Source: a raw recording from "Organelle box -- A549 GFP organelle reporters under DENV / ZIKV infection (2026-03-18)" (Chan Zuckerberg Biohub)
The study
Live human A549 lung adenocarcinoma cells, each well carrying one GFP-tagged organelle marker, are imaged every 6 h on a spinning-disk confocal: Dengue-infected, Zika-infected and two uninfected wells. It is an imaging collection, and this field was not chosen for what it shows; it may be uneventful.

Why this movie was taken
It is one of 9 MAP4 fields of the Zika well (D1); matching movies cover Dengue (C1) and uninfected wells (A1, B1). Left: GFP-MAP4, a microtubule marker, as a maximum projection that may not span the cells' whole depth (gamma 0.7, fixed contrast; brightest parts can saturate). Right: label-free phase of the same field, one plane, reconstructed from brightfield. Only 4 frames, at 0, 6, 12 and 18 h after the first; filming began a few hours after virus was added, exact delay and dose not given. 0.353 µm per pixel, each panel about 210 µm wide. No channel reports which cells are infected. Cells can move, divide or detach unseen between frames. Bleaching, drift and focus are uncorrected. Fields of one well may overlap and are not independent replicates.

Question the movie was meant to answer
Over 18 h in a Zika-exposed well, do the MAP4 pattern, cell shape or cell number change, and if so, how and in which cells?

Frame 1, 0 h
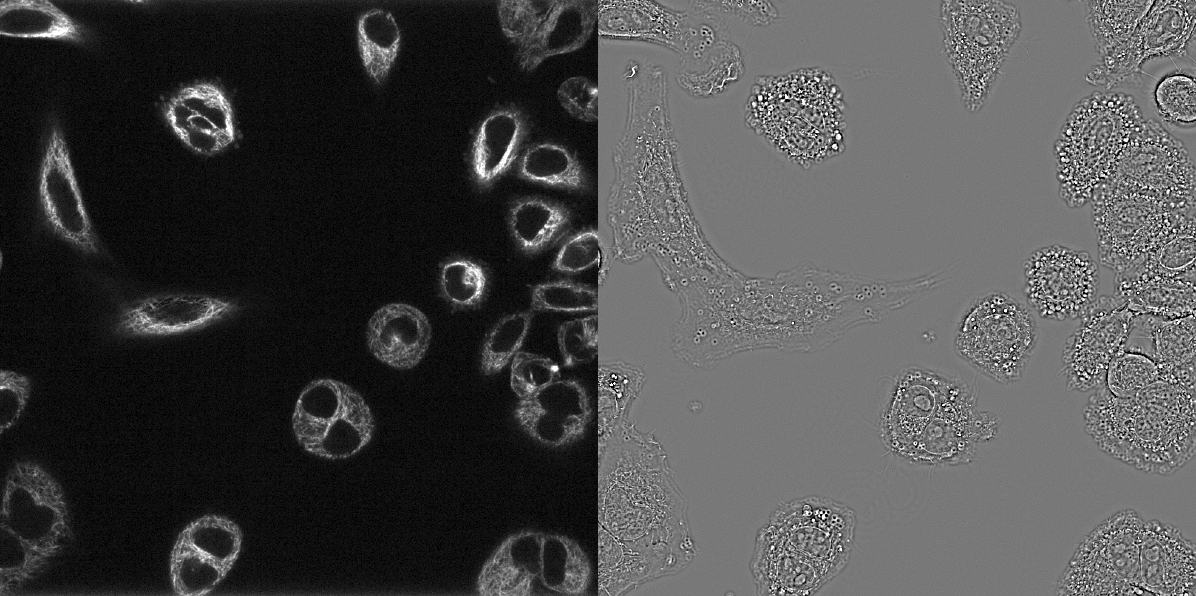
Microtubules in these A549 cells form the tracks that position the nucleus and ER, carry vesicles and, at division, build the spindle. MAP4 binds along the microtubule lattice and helps stabilise it, so GFP-MAP4 reports the interphase network and leaves nuclei as dark voids. Zika replicates on remodelled ER; in other work it gathered microtubules into a cage around its replication site in astrocytoma cells (PMC8699624) and around that site plus the nucleus in A549 cells (PMC13288479), and in human myoblasts it caused vacuolation and death (PMC7508361). The experiment asks whether such changes emerge here, although no signal identifies infected cells.

Most cells are attached and in interphase, with filaments wrapping the nucleus. Two elongated cells align their microtubules with their long axis; their thin lamellae, clear in phase, carry little MAP4 signal, perhaps because the projection misses the basal layer. Several other cells are compact and granular, and some show two nucleus-sized voids, suggesting binucleate cells. One isolated compact cell is unusual: thick MAP4 bundles surround and cross several dark compartments, and small blebs fringe its edge. Vacuolation, a lobed nucleus or stress could explain this, and infection cannot be assigned. Cells on the crowded side are probably dividing: a smooth, round cell there carries a compact, very bright MAP4 spot at its margin, facing a second spot in its neighbour about 6 µm away, as expected of the microtubule bridge between two daughters late in cytokinesis. Another smooth, round cell is cut by the field edge and cannot be staged. This variety is the baseline, already hours after virus addition.

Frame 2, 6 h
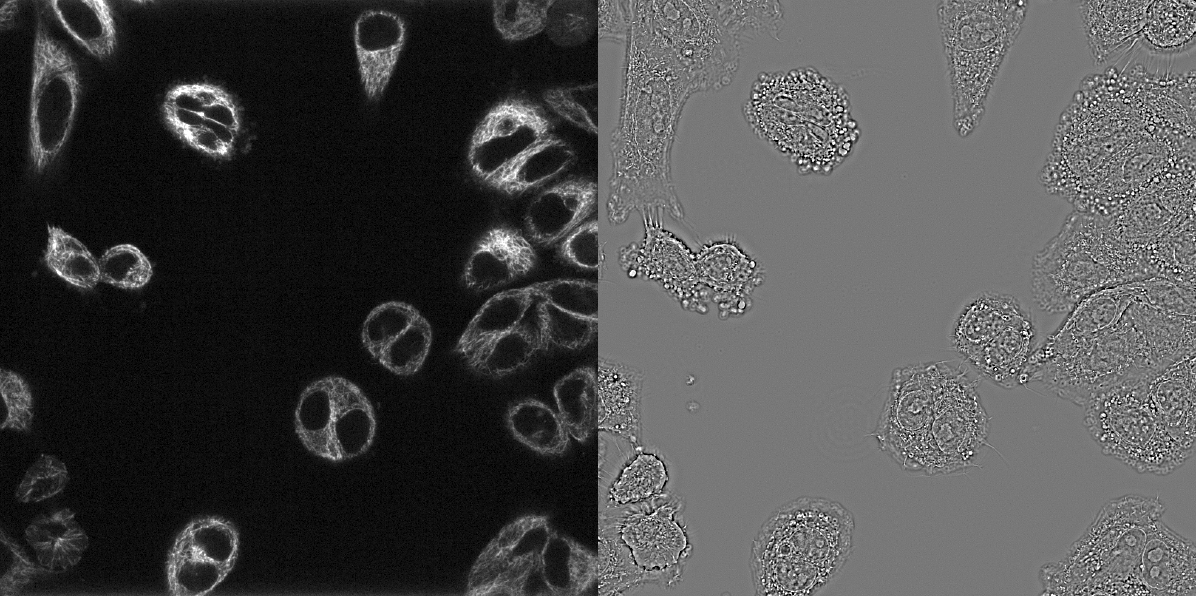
The population is mostly spreading and dividing, with no obvious collapse of microtubules. One cell is in mitosis at the top of the crowded group: it has rounded up on retraction fibres, its MAP4 is mostly diffuse in the cytoplasm, and a small cluster of filaments at its centre is probably the spindle. Near the elongated cells, two small blebbing cells now meet at a narrow neck, each with a MAP4-wrapped nucleus and retraction fibres. They are probably daughters finishing cytokinesis, perhaps of the elongated cell no longer seen, although the division itself went unseen. Two rounded cells in the lower corner, one with microtubules radiating from its centre, may be another recent pair.

In the crowded group, cells have flattened and their filaments fan out to one side of the nucleus. Smooth round cells in its middle are gone, so respreading after division fits better than wholesale detachment, though individual identities are uncertain.

Two compact cells keep their paired voids, supporting stable binucleation. A neighbour's single indented void now reads as two, with a thin MAP4 partition between them: an unseen division into two closely joined daughters, failed cytokinesis or a turned lobed nucleus. The isolated bundled cell still holds its slit-like compartments and blebs, so its state persists. None of this identifies infection.

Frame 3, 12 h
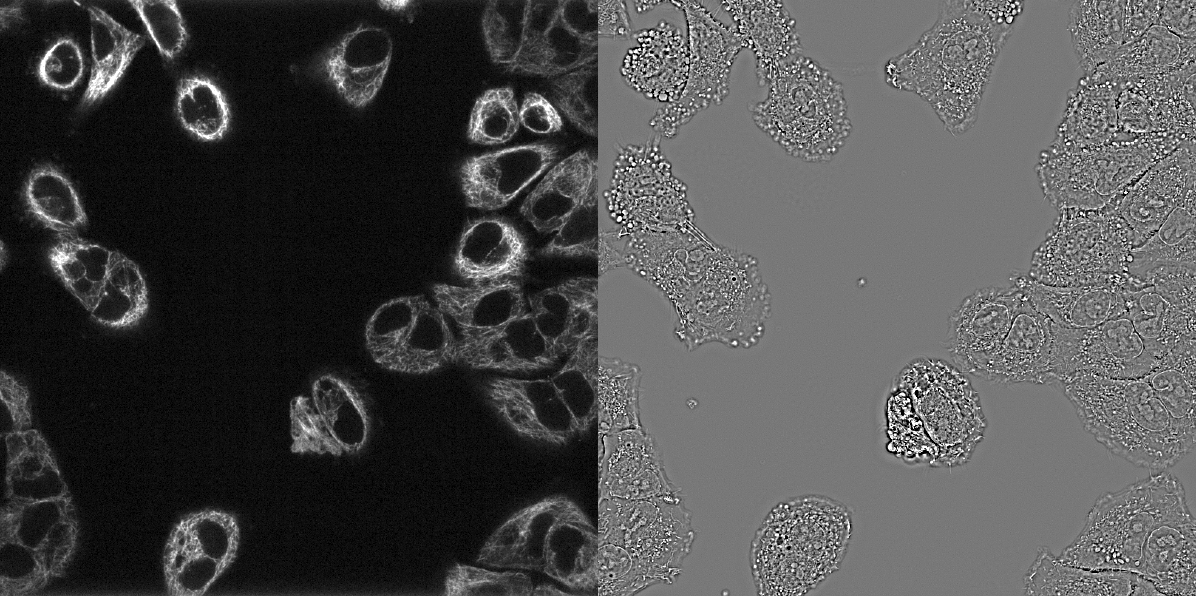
Cells of the crowded group keep spreading and building filament networks, but on the sparse side several cells have begun to contract, and one compact cell or pair is now partly collapsing. In that body one MAP4-wrapped void persists; the other has been replaced by a blebbing, dense mass with streaky MAP4, its stepped edge perhaps reflecting movement during the stack. Probably one of two tightly joined cells is dying, so my earlier reading of stable binucleation is doubtful here. Local contraction is possible, and infection remains unassigned.

The contracting cells lie where cells with broad lamellae had spread. They are compact, fringed with blebs, and hold their MAP4 in a thick ring around the nucleus, so microtubules persist while the cortex blebs. The cell now near the isolated bundled cell's position is probably the same one: its crossing bundles gave way to one indented void, and its blebs are smaller but still present, favouring a changing but non-lethal state.

Division products elsewhere are spreading. The narrow-necked pair has flattened along a straight shared border, its footprint growing by about a third, although one of the two now has several rounded MAP4-free compartments, perhaps a lobed nucleus or early vacuoles. The rounded cells in the lower corner have spread too, no rounded cell remains where the mitotic one stood, and two small neighbours in the crowded group may be new daughters. No population-wide microtubule caging or collapse is evident.

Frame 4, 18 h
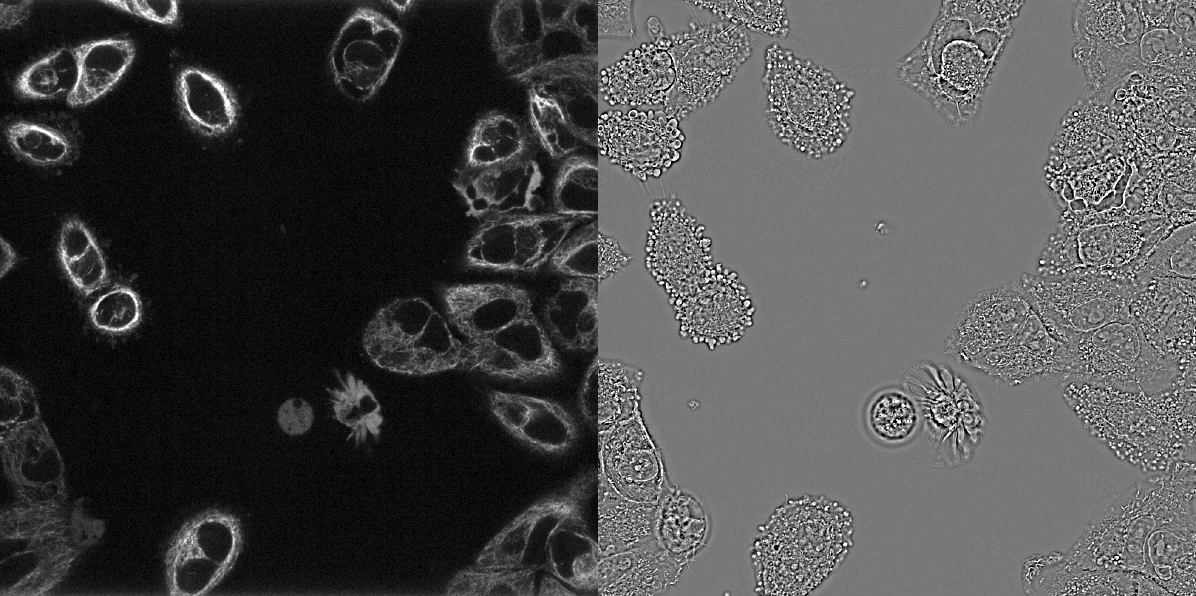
Contraction on the sparse side has deepened: more cells have pulled in their lamellae, blebs are larger and more numerous, and microtubules are packed around the nucleus. The flattened pair has probably become the two compact, bleb-fringed cells there; together they cover about a seventh less area, and their open MAP4 lattices are now thick rings. The formerly bundled cell is also more strongly blebbed, with a single ringed void. Raised cortical contractility would explain this; a microtubule cage driven by Zika, which in infected A549 cells can enclose the nucleus as well as the replication site (PMC13288479), or general stress are also possible.

Death has now spread within the collapsing pair. One body is a sphere and the other is thrown into petal-like protrusions, both with MAP4 diffuse rather than filamentous, which supports two cells dying in sequence. A dense round cell in the lower corner looks similar.

A different change appears in the upper isolated cell. Smooth, clear spaces without MAP4 filaments have opened inside it, leaving a shell of microtubules outside and a granular core, about 14 µm across, that holds a MAP4-rimmed void and a mesh of filaments. The core probably contains the cell's own nucleus, isolated by swollen vacuoles; an engulfed cell is the alternative. A cell in the crowded group has similar sharp-edged spaces around a shrunken core, but its MAP4 is smeared into smooth sheets, so it is probably dying. Most other crowded cells keep their filament networks. The change is therefore uneven, and without an infection reporter this field cannot assign it to Zika.

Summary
MAP4-decorated microtubules in A549 cells position the nucleus and ER and help set cell shape, while actomyosin and adhesion govern spreading. At 0 h, already hours after virus addition, the cells ranged from elongated to compact. Division continued: a probable late cytokinesis was caught at 0 h and a rounded mitotic cell with a faint probable spindle at 6 h. From 6 to 12 h filaments fanned out in the crowded group, and a narrow-necked pair, probably daughters, flattened along a shared border.

At 12 h one half of a compact body, first read as binucleate, had collapsed. By 18 h two separate bodies with diffuse MAP4 lay there, so it was probably two tightly joined cells dying in sequence. Sparse-side cells began to retract, bleb and pack MAP4 into thick perinuclear rings by 12 h, and more strongly by 18 h. Because those rings remained filamentous, this looks like a contractile or stressed state distinct from the dying pair. Most crowded cells kept spread networks, but by 18 h clear, sharp-edged spaces had opened around a granular core in the upper isolated cell and in a crowded cell whose MAP4 had lost its filaments.

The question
The movie answers this partly. MAP4 pattern and cell shape do change: filaments spread at 6 and 12 h, while from 12 h sparse-side cells contract, with thick perinuclear rings; much of the crowded group stays spread. At least two cells appear to die (12 and 18 h); a dense round cell in the lower corner and a vacuolated crowded cell at 18 h may be two more. Net cell number is unresolved, because divisions, deaths and cells crossing the field edge overlap.

Other fields give a limited comparison. From 12 to 18 h the area covered by cells grew by 7 to 15% in three uninfected fields, but changed by only -3 to +2% in this and two other fields of the Zika well. Clear spaces around a granular core appear at 18 h in both other Zika fields and were not found in the three uninfected ones. Some uninfected cells also bleb, so blebbing alone is not a sign of infection. With one Zika well, possibly overlapping fields and no infection reporter, this links halted growth and vacuolation to the Zika well without showing which cells are infected or that the virus is the cause.

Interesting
1. Perinuclear MAP4 rings accompany blebbing, most strongly in sparse cells at 12 and 18 h. Neighbour contact may restrain contractility, or Zika may build cages there; in infected A549 cells a microtubule cage can enclose nucleus and replication site together (PMC13288479). The association is fairly clear; the cause is not. Test by staining for envelope protein or dsRNA, scoring local density across all wells, and adding a ROCK inhibitor.

2. Clear, sharp-edged spaces isolate a granular core in the upper isolated cell and a crowded cell at 18 h. Vacuoles swollen from the ER fit best, since Zika vacuolates human myoblasts (PMC7508361) and the feature recurs in this well's other fields; an entotic vacuole around an engulfed cell is the alternative. I am fairly sure they are new, but less sure what they are. Test with DNA, ER and membrane dyes, full z-stacks and shorter intervals.

3. The lower isolated cell keeps two voids in all four frames, suggesting stable binucleation, though the dying pair shows that two joined cells can look alike. Confidence is moderate. Test with nuclear and membrane labels; if it is binucleate, film earlier to separate failed cytokinesis from fusion.

